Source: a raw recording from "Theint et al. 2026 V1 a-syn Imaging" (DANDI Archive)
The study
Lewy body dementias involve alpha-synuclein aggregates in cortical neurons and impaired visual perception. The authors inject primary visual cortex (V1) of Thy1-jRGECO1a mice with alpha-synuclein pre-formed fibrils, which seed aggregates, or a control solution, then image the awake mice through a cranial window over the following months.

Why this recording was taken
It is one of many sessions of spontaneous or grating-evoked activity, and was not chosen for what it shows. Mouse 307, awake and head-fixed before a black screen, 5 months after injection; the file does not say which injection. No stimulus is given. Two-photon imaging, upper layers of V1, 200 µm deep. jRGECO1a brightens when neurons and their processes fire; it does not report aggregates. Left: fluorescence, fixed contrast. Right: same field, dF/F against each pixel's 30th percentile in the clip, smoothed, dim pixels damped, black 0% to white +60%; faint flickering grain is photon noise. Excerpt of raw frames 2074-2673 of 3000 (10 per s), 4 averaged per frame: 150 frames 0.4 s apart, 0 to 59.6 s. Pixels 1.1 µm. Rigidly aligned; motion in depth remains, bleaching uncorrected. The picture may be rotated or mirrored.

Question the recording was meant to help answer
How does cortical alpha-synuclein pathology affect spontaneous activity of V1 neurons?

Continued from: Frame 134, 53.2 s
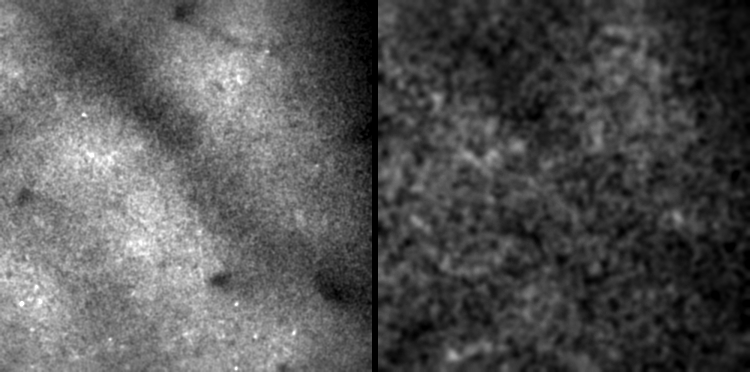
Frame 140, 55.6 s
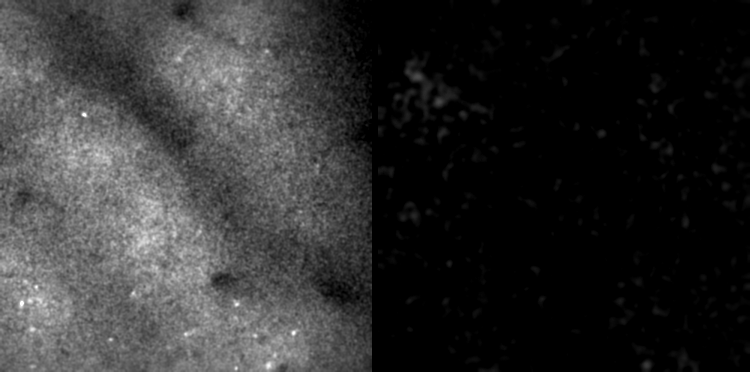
The shared drive ebbs in steps and then lapses. Neuropil dF/F is about 9% up at 53.6-54.0 s, 3% at 54.4 s, 8% at 54.8 s and 5% at 55.2 s, and is about 7% below baseline now. The stepwise decline probably reflects weakening volleys of input to dendrites and axons; the last drop is no faster than calcium decay allows. The left flank of the vessel shadow keeps the most signal throughout, about 12% at 55.2 s, as it did at 49.2 s, so this patch may receive stronger local drive. Persistent specks and vessels hold their places, which gives no support to tissue tilting out of focus, though a small shift cannot be excluded.

A lower-edge neuron fires at 53.6 s, is weaker at 54.0 s and nearly gone by 54.4 s, as after a short burst; it is the cell that fired at 30.4 s. Several upper-cluster spots at 54.0 s are weak and last one frame. A small ring beside the vessel shadow at 54.8 s marks a neuron also recruited in the surge at 16.8 s. These may be brief bursts, but each is close to the noise.

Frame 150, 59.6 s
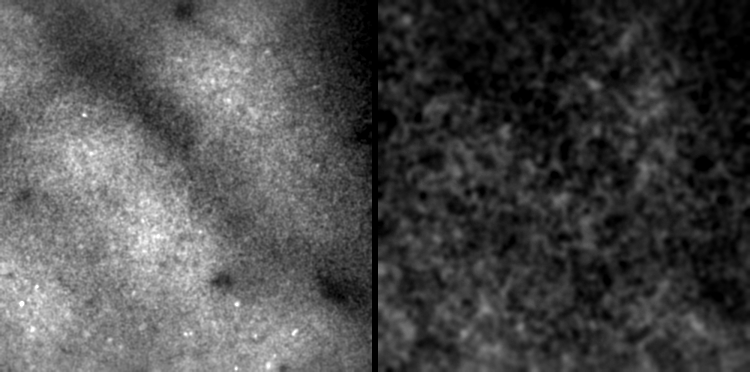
Two neurons, one just above the dark lower vessel and one near the lower edge, give some of the clearest evidence of spiking in this clip. Both are soma-sized and strongly bright in fluorescence and dF/F at 56.4 s. By 56.8 s the lower-edge cell has about three quarters of its signal and the other about half; the upper one is nearly gone by 57.2 s while the lower-edge cell lingers weakly to 57.6 s. Neighbouring specks keep their places, so short bursts with decaying calcium fit well, perhaps from shared input. Both have fired before, the lower-edge cell at 29.2, 40.0 and 48.8 s and the other at 29.2 and 51.6 s, sometimes together.

Neuropil dF/F rises by about 11% with them at 56.4 s, dips, climbs to about 17% at 58.0 s, is near baseline by 58.4-58.8 s, falls about 13% below it at 59.2 s and is about 13% above it now. Such swings most probably reflect shared drive to dendrites and axons, switching on and off within a second. The lower-left neuron fires again at 58.8 s, as the neuropil fades. With the injection unknown, none of this shows an effect of alpha-synuclein.

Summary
Pyramidal neurons in upper V1 report spiking through jRGECO1a: calcium entry brightens their cell bodies, while weak signals from many dendrites and axons sum into the neuropil glow. Recurrent inputs and arousal normally keep this network active without a stimulus. The clip opens near baseline (0.0 s). Neuropil signal then swings throughout, from about 16% below baseline (16.0 s) to 31% above it (16.8-17.2 s), with sharp bursts at 26.4, 29.2, 38.4, 39.2 and 48.0 s and slower waves such as 51.2-52.4 s. Bursts often end within 0.4 s, which fits the sensor in this mouse line, whose signal halves in 110-180 ms in V1 [PMC6181368]. Persistent specks and vessels keep their place and contrast through these swings, so they are probably mostly real shared drive; small shifts in depth cannot be excluded. More neurons fire in the brightest frames than in the dimmest. The same cells recur: a lower-edge neuron at 29.2, 40.0, 48.8 and 56.4 s, a right-side neuron at 3.6, 12.8 and 16.8 s, an upper-cluster neuron at 1.6, 24.0, 24.8 and 26.8 s, and a lower-left neuron sustained from 30.4 to 31.6 s.

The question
This movie does not answer how alpha-synuclein pathology affects spontaneous V1 activity. The injection is unknown, the sensor does not show aggregates, and there is no control or earlier session of known treatment to compare. It does show that V1 remained spontaneously active in this mouse, with sparse somatic bursts over shared neuropil drive. It cannot show whether that activity is normal, reduced or excessive. Similar recordings from other mice of unknown injection swing by about 9 to 31%, so the large swings here are not by themselves a sign of disease. In somatosensory cortex, mice injected with fibrils in the striatum showed more spontaneous activity and more synchrony nine months later [PMC8643497]; testing that here needs many mice of known injection, with neuropil subtracted from each cell and depth motion measured.

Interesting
1. Some neurons fire independently of the neuropil (26.8, 30.4-31.6, 36.0 and 50.8 s), although recruitment is greater during surges (16.8-17.2 s). Their spiking may follow local or selective inputs. Confidence is moderate. Imaging several planes with a calcium-insensitive second label, then correlating somata with motion-corrected neuropil, would test this.

2. One upper-cluster neuron shows a bright cytoplasmic ring with little dF/F (16.8, 32.4 s), yet fires clear transients at other times (1.6, 24.8, 26.8 s). It therefore probably holds more sensor and is not a silent or failing cell; raised resting calcium is possible but less simple. Lifetime imaging of a suitable calcium sensor, or a co-expressed reference protein, could separate these.

3. Small bright specks persist in the same places with steady contrast (0.0 to 59.6 s). They are probably mostly jRGECO1a in lysosomes, since bright puncta of this sensor overlap LAMP-1 [PMC4846379] and lysosomal accumulation occurs in Thy1-jRGECO1a mice [PMC6181368]; lipofuscin could contribute. They do not respond to activity, so they can serve as a focus reference. Spectral imaging, unlabelled littermates, and staining for LAMP1 and phosphorylated alpha-synuclein would test their identity.

